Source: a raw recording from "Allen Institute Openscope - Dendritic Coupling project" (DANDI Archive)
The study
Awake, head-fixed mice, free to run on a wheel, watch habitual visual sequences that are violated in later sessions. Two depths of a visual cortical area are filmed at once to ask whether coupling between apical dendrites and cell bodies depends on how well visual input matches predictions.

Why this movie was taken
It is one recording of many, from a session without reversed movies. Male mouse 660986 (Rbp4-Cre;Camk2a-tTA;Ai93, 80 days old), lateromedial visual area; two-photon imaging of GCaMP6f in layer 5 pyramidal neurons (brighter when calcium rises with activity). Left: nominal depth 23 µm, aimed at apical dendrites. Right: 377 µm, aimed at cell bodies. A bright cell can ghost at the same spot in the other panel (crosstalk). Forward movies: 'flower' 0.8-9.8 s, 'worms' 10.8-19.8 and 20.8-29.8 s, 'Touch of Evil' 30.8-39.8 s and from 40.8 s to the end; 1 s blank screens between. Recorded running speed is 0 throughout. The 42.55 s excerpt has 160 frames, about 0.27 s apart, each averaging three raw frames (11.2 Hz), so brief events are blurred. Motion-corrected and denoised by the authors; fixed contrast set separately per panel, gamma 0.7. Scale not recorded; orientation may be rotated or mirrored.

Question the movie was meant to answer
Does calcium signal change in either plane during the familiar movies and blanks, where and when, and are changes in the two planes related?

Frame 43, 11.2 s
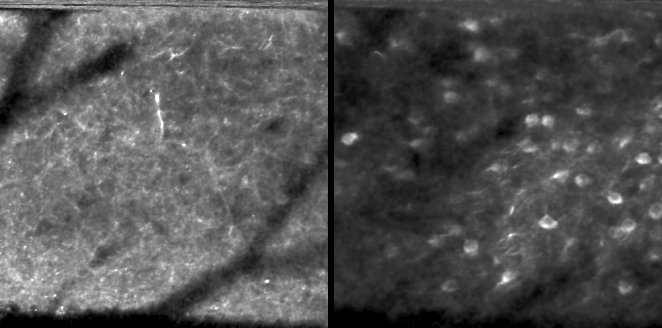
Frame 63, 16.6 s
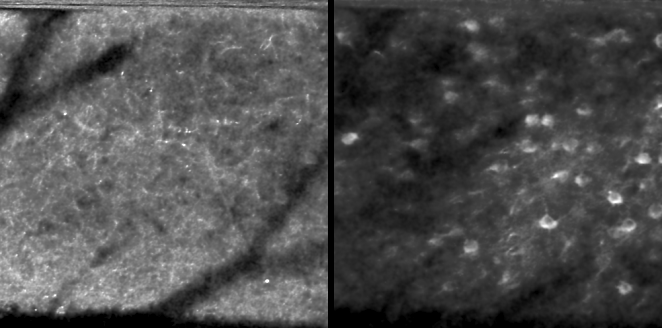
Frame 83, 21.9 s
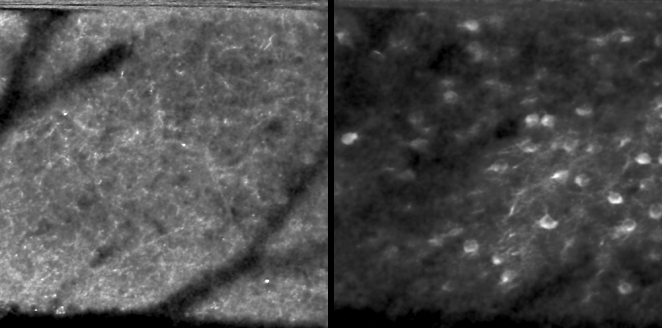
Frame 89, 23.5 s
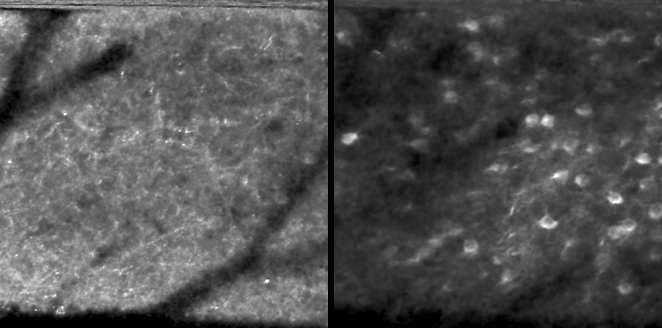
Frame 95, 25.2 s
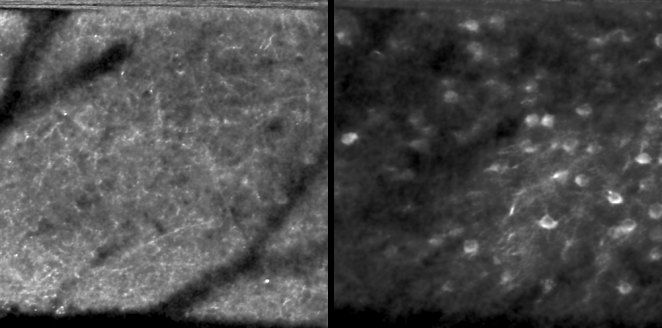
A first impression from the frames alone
The two worms showings replay a sparse sequence of different cells and neurites at matching movie times. Seen: an onset group at 11.0-11.2 and 20.9-21.1 s, the oblique branch pair at about 14.2 and 24.1-24.4 s, a spot and a blurred cell about 5 s into each showing, and puncta rows at 16.1-16.3 and 26.2-26.5 s. The earlier summary counted 10 of 13 repeatable deep sites peaking within about half a second of the same movie time, with about 3 expected by shuffling. Inference: stimulus-locked drive that tiles the movie with different elements, in both layer 5 somata and layer 1 neurites. There are only two showings, back to back, so short-term state or matched eye movements could contribute.

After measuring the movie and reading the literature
Repeated film clip re-evokes activity at matching times
When the same 9-second film was shown twice to a stationary mouse, 6 of 30 active deep spots and 7 of 49 active superficial spots (only about three of these clearly specific to that film) peaked at the same moments of both showings, while most spots, including the brightest superficial dendrites, did not repeat.

The decisive tests, all worms repeats of the session with pupil position, could not be run: the clip holds two showings and no eye data. What follows is what two showings can bear.

A minority of elements repeat. Of 30 deep sites chosen blind to timing, 6 peaked within 0.56 s of the same film time in both showings; of 49 superficial sites, 7 did (1.4 expected in each). Different-film pairs gave 0-2 matches, none significant. Whole activity patterns agree: matched film time stands out in the deep plane (0.203 against -0.053) and less in the superficial (0.103 against -0.027), and is flat for all five different-film pairs.

The claim must be narrowed. Sites are partly duplicates; merged, the counts are 3 of 6 deep (p=0.04) and 4 of 8 superficial (p=0.011). Four superficial matches fall near film end, three in sites also active in other films; three superficial sites are clearly film-specific. Dropping 1% of blocks brings the superficial ridge down to its off-lag maximum. Most active sites do not repeat on time (23 superficial, 11 deep), including the bright dendrites at 11.2 and 24.1 s. Agreement fades after about 6.5 s: no tiling.

Other movies support film drive. In the same mouse in AM, worms matches worms across an intervening film, in both planes. Forward flower matches forward-then-reversed flower for about the first 6 s. A second mouse repeats in 2 of 3 flower pairs. Against: in mouse 690 different films match too, because some cells follow trial phase, and 078 has small different-film ridges. Film specificity is thus seen in 3 of 4 testable movies.

Could the processing make it? Denoising broadens similarity by a few seconds around the diagonal, not at 10 s; that it cannot reach that far is inference. Averaging three frames limits timing to about 0.27 s and can blend brief events, but cannot align two showings. Excerpting limits the test to two showings. No duplicated neighbouring frames; residual shifts are at most 0.1 px. Deep signal does leak into the superficial panel, but the film-specific superficial sites have only 3-6% in the deep one.

Seen: matched timing. Untested: retinal drive versus film-locked eye movements, and which cells own the superficial processes.

Sparse, precisely timed film responses are established in V1 (PMC8397750; layers including 5, PMC8397766) and AM-PM (PMC10619982). What remains is a few superficial processes in LM sharing that timing, a modest and preliminary addition.

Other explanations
1. Matched eye movements or arousal, about 8%: the decisive test (pupil and all worms repeats of the session) could not be run. Against it, whole-field brightness does not repeat between showings (r -0.12 and -0.05).
2. Locking to trial phase (onset, end, blank) whatever the film: about 5% as the whole explanation here, but it probably explains some of the 4 late superficial matches. It is real in 690, where cells fire around the blanks or about 4.3 s into four films.
3. Back-to-back carry-over, about 3%: adjacent different films do not match, and 078 repeats across an intervening film.
4. Crosstalk: about 5% for the superficial plane. Leakage from deep to superficial is real: other-plane peak 0.09-0.49 of the deep site's own. But the superficial ridge survives masking (0.103 to 0.100), and the three film-specific superficial sites have only 3-6% in the deep plane.
5. Residual motion, about 1%: shifts at most 0.1 px and uncorrelated or weakly correlated between showings (r -0.38 to 0.32).
6. Denoising, 3-frame averaging, duplicated frames: under 1% (see full report).
7. Chance: about 2% deep, 8-10% superficial, given the merged-site tests.

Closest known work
Nearest: PMC8397750 (Xia 2021; opened by passages). V1 layer 2/3 cells give sparse episodes, precise in time and variable in gain, to a repeated Touch of Evil clip. Same phenomenon; differs in area, layer and no dendrites.
PMC8397766 (opened by passages): reliable movie responses across layers including layer 5, drift across weeks not explained by eye movements. V1, no simultaneous tuft plane.
PMC10619982 (opened by passages): movie-fields in nearly all visual units including AM-PM, uneven across the film, present in immobile mice. Electrophysiology, no dendrites.
PMC6974354 (opened by passages): V1 layer 5 tuft activity rises with visual stimulation and is highly coupled to soma. Gratings, not repeated film timing.
PMC10192216 (abstract only): somata and apical dendrites over days.
PMC6948932 (Allen survey, id from memory): could not be opened, not used.
Left as possibly new: single-showing repeat timing in the superficial plane of LM beside deep cells, resting here on about 3 film-specific superficial sites.

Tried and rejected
Rejected: global brightness, residual motion, pure crosstalk, back-to-back state as the whole explanation. Not supported: film tiling, since agreement fades after about 6.5 s.
Not relied on: mean per-site correlation. It was 0.30 deep (null SD 0.066) but only 0.10 superficial (null SD 0.052), and two different-film pairs also ranked 1 of 34 shifts (superficial flower-worms2 0.074; deep worms1-Touch of Evil 0.113).
Went against the reading: merged-site counts, late non-specific superficial matches, superficial ridge lost on dropping 1% of blocks, shared ridges in 690 and weak ones in 078, the non-matching F1-F2 pair of 858.
Could not be run: other worms repeats of the session, pupil covariate, raw undenoised frames.

